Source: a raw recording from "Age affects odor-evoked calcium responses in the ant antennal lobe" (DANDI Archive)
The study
The authors image the antennal lobe of living clonal raider ants (Ooceraea biroi) during odour delivery, asking whether odour coding differs between nurse-like ants about two weeks old and forager-like ants about two months old. Odours are five general odorants and two alarm pheromones, at 3% or 48% in paraffin oil; the solvent is also given.

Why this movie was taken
It is one of many recordings in that comparison, not chosen for what it shows. A 15-day-old line B worker received 3% 3-hexanone, a general odorant, triggered from 2.4 to 7.4 s. GCaMP6s reports calcium in Orco-positive olfactory sensory axons in the glomeruli. Right antennal lobe, two-photon; up is lateral, right is anterior (the picture may be rotated or mirrored). Top row: mean of 4 planes 25-70 µm deep; bottom: 4 planes 85-130 µm deep. Left: fluorescence, contrast set separately per row. Right: dF/F against the first 3 volumes (dark grey no change, brighter a rise, black a fall). 40 volumes, 1.21 s apart, 0-47.18 s; 0.385 µm per pixel. Only 8 of 33 planes are used, so other glomeruli are missed. Planes are aligned in x and y only; depth shifts can cause flicker or mottling, and bleaching slow dimming.

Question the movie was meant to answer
Does calcium in the sensory axons change around the odour, and if so where, when and for how long?

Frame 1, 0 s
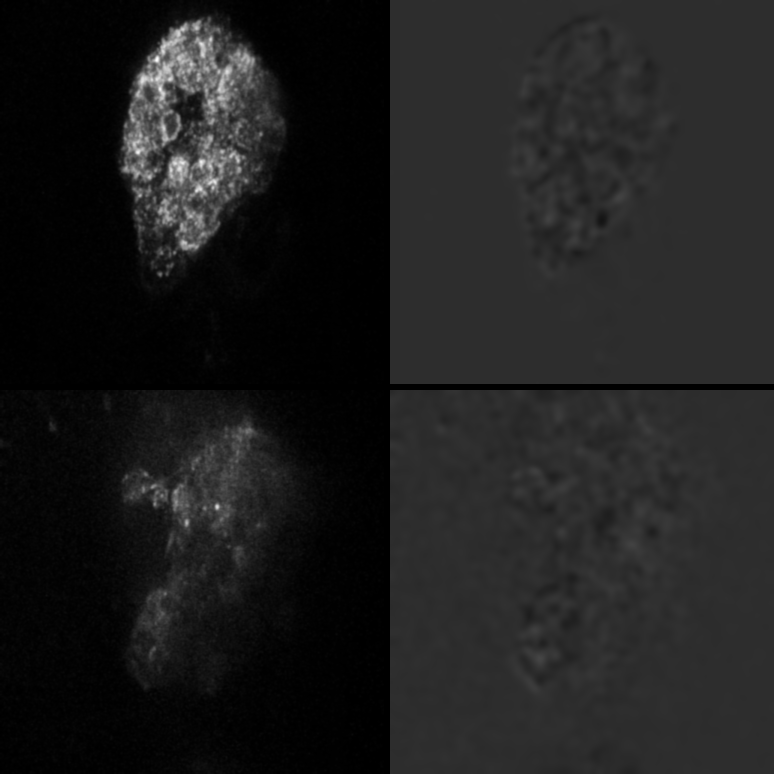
The sensory axons are at rest, about 2.4 s before the odour trigger. Each olfactory neuron has its cell body in the antenna, where an odorant receptor and its partner Orco form an odour-gated cation channel. Odour binding normally depolarises the neuron, and its spikes travel to the antennal lobe, where calcium entering the axon terminals drives transmitter release and brightens GCaMP6s. In insects generally, neurons with the same receptor converge on one glomerulus, so an odour's identity can be read from which glomeruli light up. This ant species has about 500 of them.

In the shallower planes the axons fill a dense neuropil of packed glomeruli, some with bright rims, where terminals probably crowd the outer shell. The dark central gap is probably fibre tract or other tissue without labelled terminals. Projection neurons and local interneurons carry no reporter and stay unseen. In the deeper planes labelled axons form fainter clusters, partly because scattering dims them, so brightness here does not rank activity.

The dF/F map shows only fine mixed mottling and no glomerulus-shaped rise. This volume belongs to the baseline, so near-zero change is expected and does not exclude steady spontaneous firing. The test is whether dilute 3-hexanone recruits particular glomeruli, and for how long.

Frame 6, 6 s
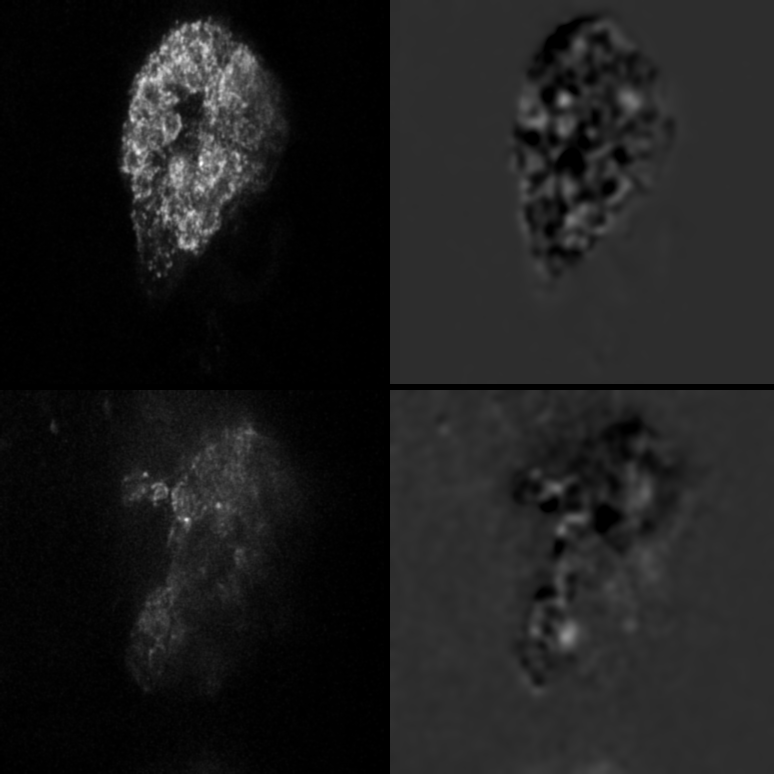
The antennal lobe most likely shifted in depth between about 5 and 6 s, during the odour, so any calcium response is mixed with tissue movement. Rises and falls appear abruptly side by side across both depth ranges. The resting anatomy changes too: the sharply rimmed glomerulus beside the central gap blurs, and a bright deep punctum fades, leaving a strong fall. Sensory axons throughout the lobe are unlikely to change their calcium in such a fine patchwork, whereas new tissue entering the planes would produce it. The ant's own muscle contractions could move the brain, perhaps prompted by the odour, but that is a guess.

For the first few seconds after the trigger, the axons show no clear glomerular response. The best candidate now is a compact, glomerulus-sized rise beside the medial deep cluster, barely hinted at 5 s. Odour-driven calcium entry should outlast the mottling and then decay after the odour ends; a displaced glomerulus should follow the tissue's position instead.

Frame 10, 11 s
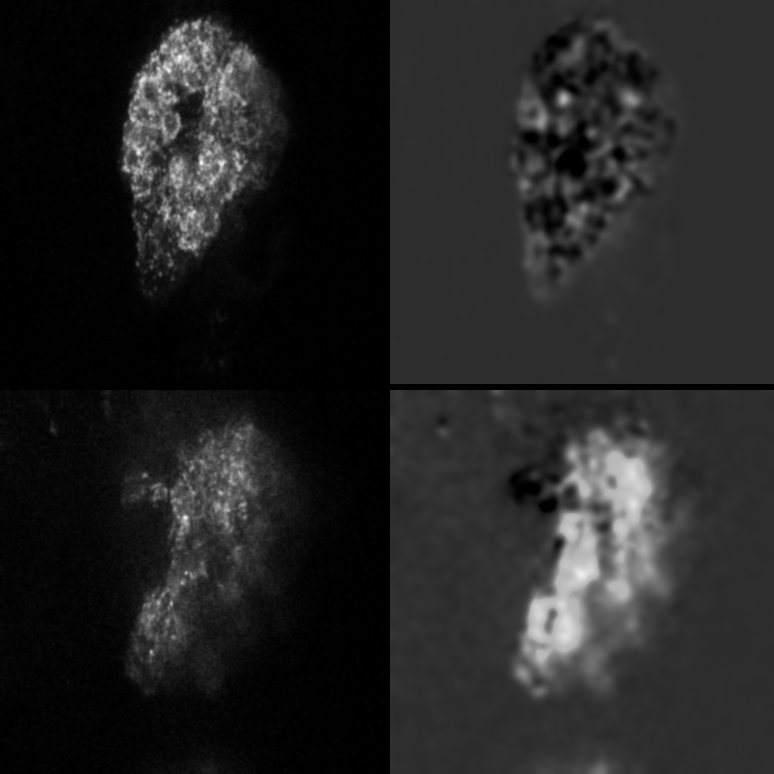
The deep part of the lobe brightens progressively, but it is unsettled whether its sensory axons are gaining calcium or brighter tissue is moving into these planes. The compact candidate beside the medial cluster is already up at 6 s and nearly twice its resting brightness by 7 s, so it starts while the odour is on. Patches in the central and lateral neuropil then join it and merge into a broad rise, with deep fluorescence about 1.5 times rest by 11 s. Most of this growth comes after the odour ends at 7.4 s, when odour-driven receptor current should normally wane; odour lingering around the antenna and slow GCaMP6s decay could prolong a response, but would less easily explain its acceleration.

The displacement at 6 s looks like one abrupt step, because the shallow glomeruli then keep almost the same pattern from 7 to 11 s. A lobe that went on moving as a block would have kept changing them, so continuing movement, if any, must be local to the deep tissue. There the evidence is mixed: the deep neuropil takes on a different, sharper punctate texture and the ringed glomeruli of the small posterior cluster fade, as a changing section would show, but newly active terminals would also alter the texture. A broad calcium rise in deep glomeruli is therefore a serious possibility.

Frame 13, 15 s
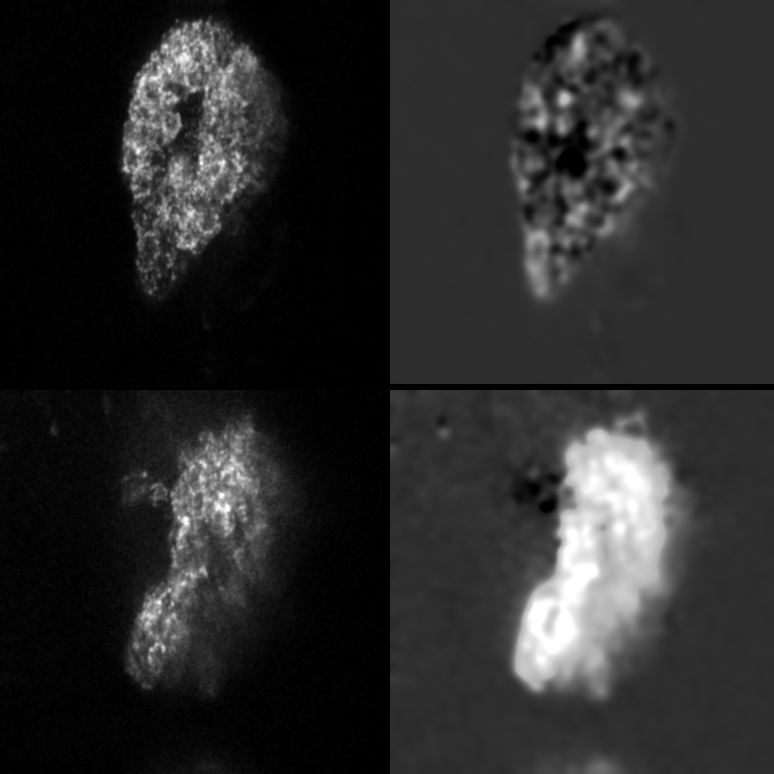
The deep axons keep brightening more than 7 s after the odour ended, now almost everywhere at once, and a real, widespread calcium gain is at least as likely as movement. Separate glomerular patches have fused into a lobe-wide rise, strongest in the medial cluster and the candidate beside it, and the weak strip between the central and lateral neuropil has filled in. Deep fluorescence goes from about 1.5 to 2.4 times rest, yet from volume to volume the puncta keep nearly the same pattern and no new jump like that at 6 s occurs.

The delay is unusual for a direct response to a 5 s odour, and GCaMP6s decay alone cannot sustain a climb this long. Calcium in insect sensory axons can nevertheless outlast an odour: some glomeruli in flies show prolonged responses after a 10 s stimulus (PMC5960692). Another 3-hexanone trial in this ant also brightened the deep axons, starting around 7 s, whereas 4-methyl-3-heptanol left them flat, so chance drift is a poor explanation, though odour-triggered movement is not excluded.

In the shallow planes the dim medial tip fills with ring-like glomeruli and rises, either because adjacent tissue enters or because faint axons become bright enough to see. The small posterior cluster stays depressed, marking the earlier displacement. The early medial candidate has been swallowed, so it can no longer be tested separately.

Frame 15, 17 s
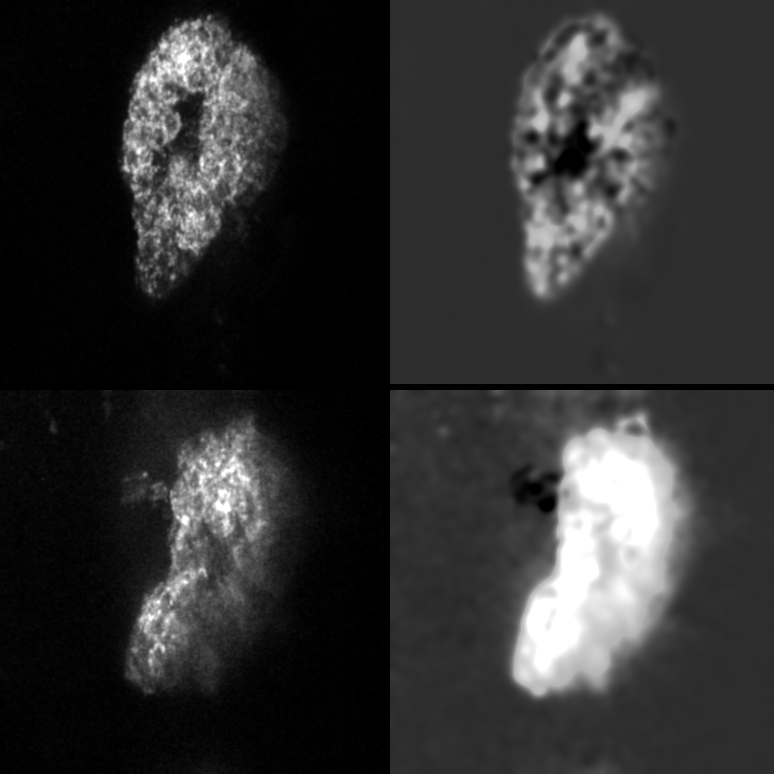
The rise now spreads through the shallow sensory axons while the deep axons keep brightening, almost 10 s after the odour ended. Mean shallow fluorescence goes from 8% to 30% above rest in 2.4 s, and the share of the shallow lobe raised by more than a fifth doubles to nearly two thirds. The gain is greatest at the medial tip, at its base and in a streak from the central gap toward the anterior side, and many patches that were falling turn neutral or positive. The deep rise strengthens most in the anterior and lateral neuropil.

Over these 2.4 s the deep puncta and lobe outline mostly hold their pattern as they brighten, so a widespread calcium gain now fits better than movement alone. The surroundings stay nearly flat and the small posterior cluster stays low, which argues against a general gain change. The persistent fall at the central gap still marks the earlier displacement, and slow depth drift could contribute.

If calcium is rising, so broad a gain implies depolarisation across many receptor types rather than selective recruitment of a few glomeruli. Odour-triggered firing that goes on building, sustained spontaneous firing or failing ion balance could each do this; the movie cannot choose among them.

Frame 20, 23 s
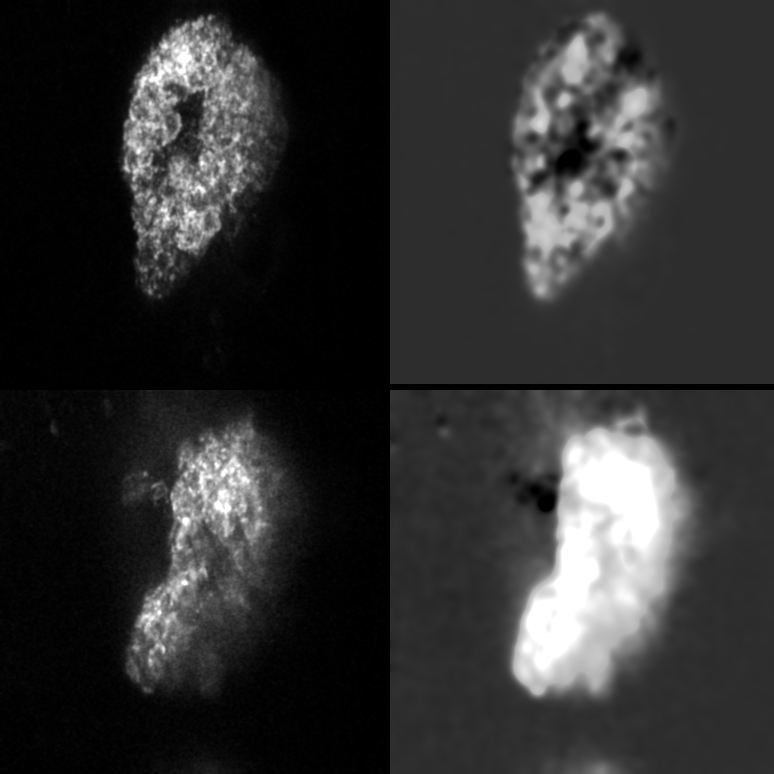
The rise has levelled off in both depth ranges and shows no decay almost 16 s after the odour ended. The deep axons reached their plateau by about 17-18 s and stay near three times resting fluorescence, holding their punctate pattern; the shallow axons add only a little and average about a third above rest. A brief 3-hexanone response should be fading by now, so either calcium is being held high, by continued firing or poor ion clearance, or the planes have settled in brighter tissue.

The anatomy is now nearly still. The small posterior cluster and the central gap recover only slightly from their falls, and the glomeruli keep the pattern they had at 17 s, so the tissue is not drifting enough to create the plateau. A new fall at the shallow lobe's anterolateral edge does suggest local deformation. Diffuse rises outside the deep lobe may be light scattered from the brighter axons, or tissue edging into the planes. A plateau at both depths over steady anatomy favours a held calcium gain, but the section lost at 6 s has not returned, so a contribution from displacement remains.

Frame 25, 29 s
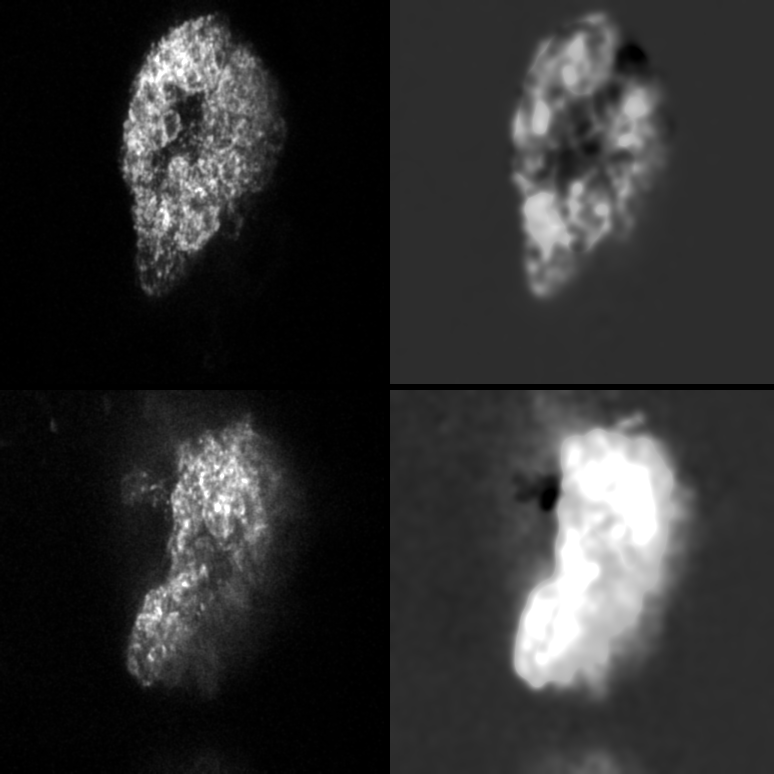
The shallow anatomy partly returns while the axons at both depths stay bright, which separates the displacement from the general rise. The fall at the central gap fades to nearly neutral by 29 s, fastest after 25 s, the rimmed glomerulus beside it sharpens towards its resting appearance, and the fall in the small posterior cluster shrinks. Meanwhile the fall at the anterolateral edge deepens into a compact patch, so tissue there is probably leaving these planes. Opposite changes a short distance apart fit uneven settling of the lobe better than altered firing.

Mean shallow fluorescence nevertheless remains about a third above rest, and the deep axons remain about three times rest almost 22 s after the odour, with only slight weakening. If displacement had produced all the brightening, it should have reversed along with the anatomy. A sustained calcium gain therefore becomes the better explanation, although uneven deformation could still hold the deep planes in brighter tissue.

The shallow rises thin out along the medial-anterior side, leaving a compact patch near the base of the medial tip. This patch rose with the rest of the shallow axons from about 13 s and is now brightest while its neighbours fade, so it is the most persistent part of the broad rise rather than a separate late response.

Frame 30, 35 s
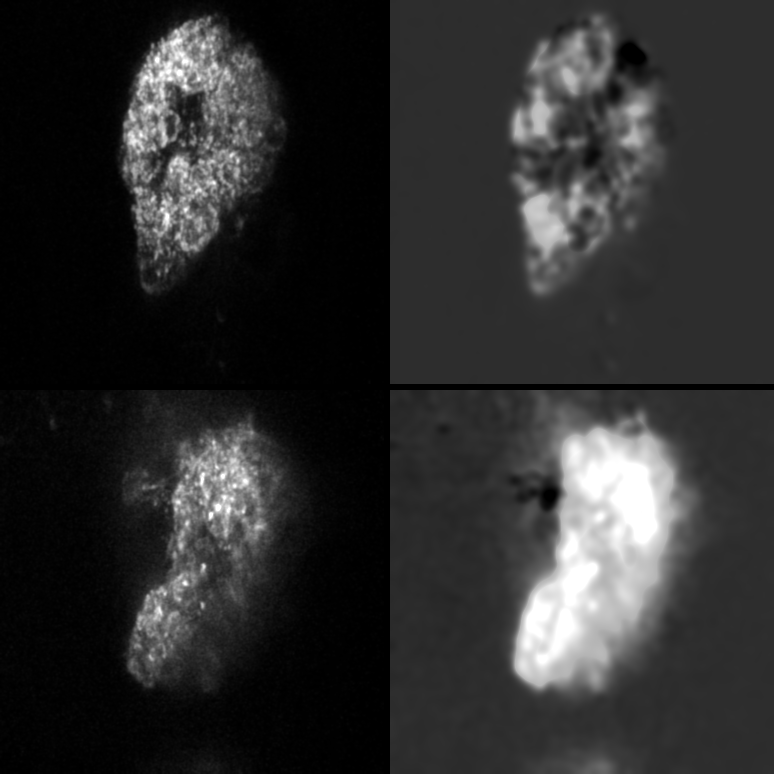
The rise begins to ease in both depth ranges, and no new odour response appears. The deep axons drop by roughly a tenth, most in the central neuropil, but stay about 2.7 times rest almost 28 s after the odour; the shallow axons fall from about a third to a quarter above rest. This is faster than bleaching alone should be, since in another trial of the same ant both depths dimmed by less than a tenth over the whole recording. Slow calcium clearance could do it, though changes in some deep puncta mean the decline cannot be read cleanly.

The lobe is probably also deforming slightly. In the shallow planes, a large glomerulus near the medial-anterior edge becomes more sharply rimmed, and the map beside it breaks from patchy rises into a ring around a low core, with a small fall next to it; a changing optical section explains such fine division better than firing. The central gap stays at its resting level, so the recovery there holds, while the rise at the posterior edge shrinks without yet becoming a fall. The anterolateral fall deepens and remains compact.

The patch at the base of the medial tip persists at more than twice its resting brightness while its surroundings fade. It could be a glomerulus holding raised calcium or one displaced into these planes.

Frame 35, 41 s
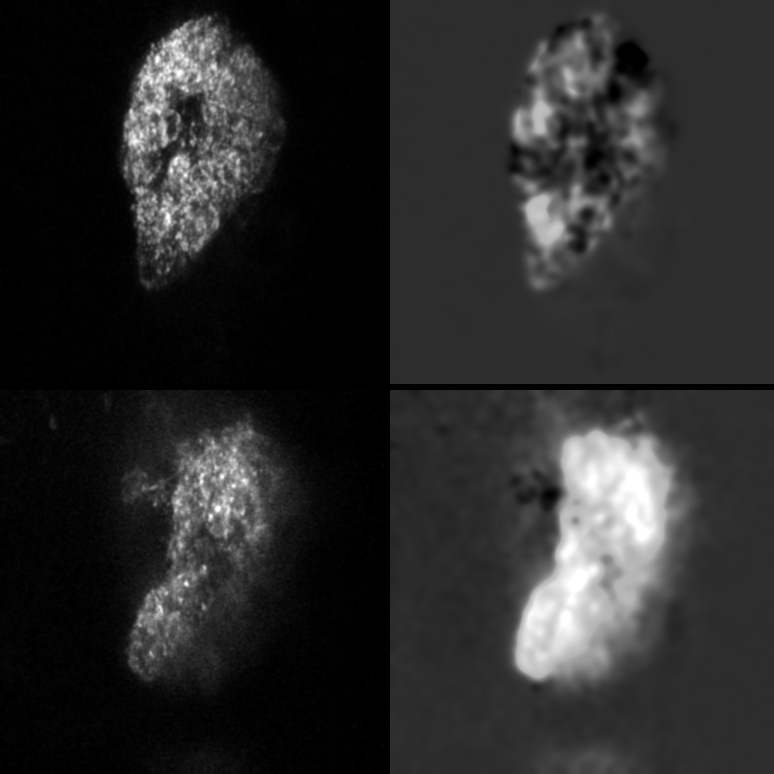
The rise is now easing throughout the lobe but remains high in the deep axons, about 2.3 times rest almost 34 s after the odour ended, and no glomerulus shows a new odour response. The weakening spreads across the medial cluster and the central and lateral neuropil, and the shallow axons fall in parallel to under a fifth above rest. Both depths lose brightness together while their patterns change little, as slow calcium clearance would produce, with bleaching adding a small part. From about 38-39 s small low spots open at the posterior edge and near the junction with the medial cluster; such local gaps suggest that the optical section is still changing as well.

The small posterior cluster supports partial return of the tissue: its fall becomes weaker and more broken, mostly at 39 s, which bleaching cannot explain. The medial tip dims and draws back slightly, either because its calcium is falling too or because tissue that entered earlier is leaving. Falls now spread around the central gap and to the posterior edge, so the lobe is not simply regaining its resting position. The patch at the base of the medial tip shrinks but stays about twice as bright as at rest.

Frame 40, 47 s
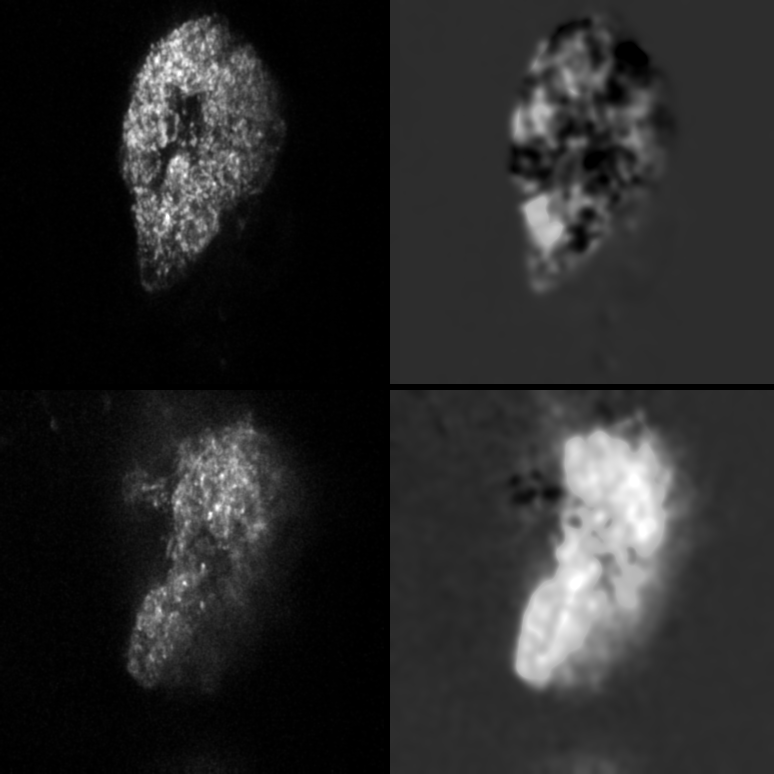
The lobe ends the recording without returning to rest, and no single glomerulus gives a clear, separate response to 3-hexanone. The deep rise keeps easing, slowly and unevenly, but is still about twice rest almost 40 s after the odour ended, highest in the medial cluster and anterior neuropil. The low spots on the anterior side of the junction with the medial cluster widen and join from about 45 s; narrow gaps opening between terminals probably mean that the section through them is still changing, while calcium clearance lowers the region as a whole.

The shallow axons average only about a tenth above rest, and falls spread around the central gap, along the posterior edge and beside the base of the medial tip. Bleaching and a changing section probably both contribute there. Against this background the patch at the base of the medial tip holds about twice its resting brightness while it contracts a little further and becomes an even, sharp-edged polygon, as one glomerulus would. It could hold raised calcium or have moved into these planes; having risen with the broad gain long after odour onset, it is not evidence of selective, prompt recruitment.

Movement during the odour could have hidden a weak, brief response, so this trial cannot show that the axons failed to respond promptly to 3-hexanone.

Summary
In this ant's antennal lobe, the axon terminals of Orco-positive sensory neurons pack into glomeruli. Odour-driven spikes normally let calcium into these terminals, and GCaMP6s reports it. At rest (0 s) the axons showed no glomerulus-shaped change. Between about 5 and 6 s, during the odour, abrupt patchy rises and falls came with altered anatomy, so the lobe most likely shifted in depth in one step. A compact deep rise beside the medial cluster nearly doubled in brightness by 7 s, then merged into a broad deep rise by 11 s. This became lobe-wide by 15 s, reached about three times rest by 17-18 s, held until about 25 s and then eased, but was still twice rest at 47 s. Shallow axons joined at 15-17 s, averaged about a third above rest until about 29 s and then declined, leaving one persistent patch at the base of the medial tip. The central gap recovered by 29 s while both depths stayed bright, so displacement does not account simply for the rise. A broad, sustained calcium gain mixed with uneven deformation fits best.

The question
The movie answers only partly. Fluorescence clearly rises after odour onset: first in the deep axons from 6-7 s, then at both depths by 17 s, lasting to the end. It is broad, slow and outlasts the odour by almost 40 s, unlike a brief response of particular glomeruli, and no single glomerulus gives a clear, separate response in these planes. Comparison makes a link with 3-hexanone probable. The deep axons also brightened during or soon after the odour in three other 3% 3-hexanone trials: to about 1.5 times rest in this same ant, 2.4 times in a second ant, and only about 1.2 times, briefly, in a third. In this same ant, 4-methyl-3-heptanol left the deep axons flat despite brief movements. The second ant's deep rise began with little change in shallow anatomy, which favours calcium. Against this, the shift at 6 s in the present trial confounds its early phase, odour-triggered movement could itself recur, and no solvent trial was compared. Prompt weak responses could be hidden or lie in the omitted planes.

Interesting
1. Axons brighten across the lobe at both depths and stay bright. Lingering odour, self-sustaining firing or poor ion clearance could hold calcium high; brighter tissue in the planes could add to it. I am confident of the brightening, moderately confident that calcium contributes, and unsure of the mechanism. In flies, calcium in these terminals adapts little during a sustained odour (PMC6581506) and can outlast a 10 s one in some glomeruli (PMC5960692). Aligning all 33 planes in depth, with a calcium-insensitive label in the same axons, would separate movement from calcium; solvent trials and antennal spike recordings would test odour dependence and firing.

2. A patch at the base of the medial tip rises with the other shallow axons, then sharpens into a polygon by 47 s while its surroundings fade. It probably outlines one glomerulus, either holding raised calcium or displaced (low confidence). Following it through depth and across repeated trials would tell; a displaced glomerulus should keep its brightness when tracked.

3. Tissue movement begins during the odour. Muscle contraction, perhaps an odour-evoked motor reaction, could deform the brain. I am fairly sure of the movement but unsure of its trigger: this ant's other 3-hexanone trial also shifted at 6 s, but it shifted before the odour arrived as well. Recording muscle activity or body movement during odour, solvent and no-stimulus trials would test this.

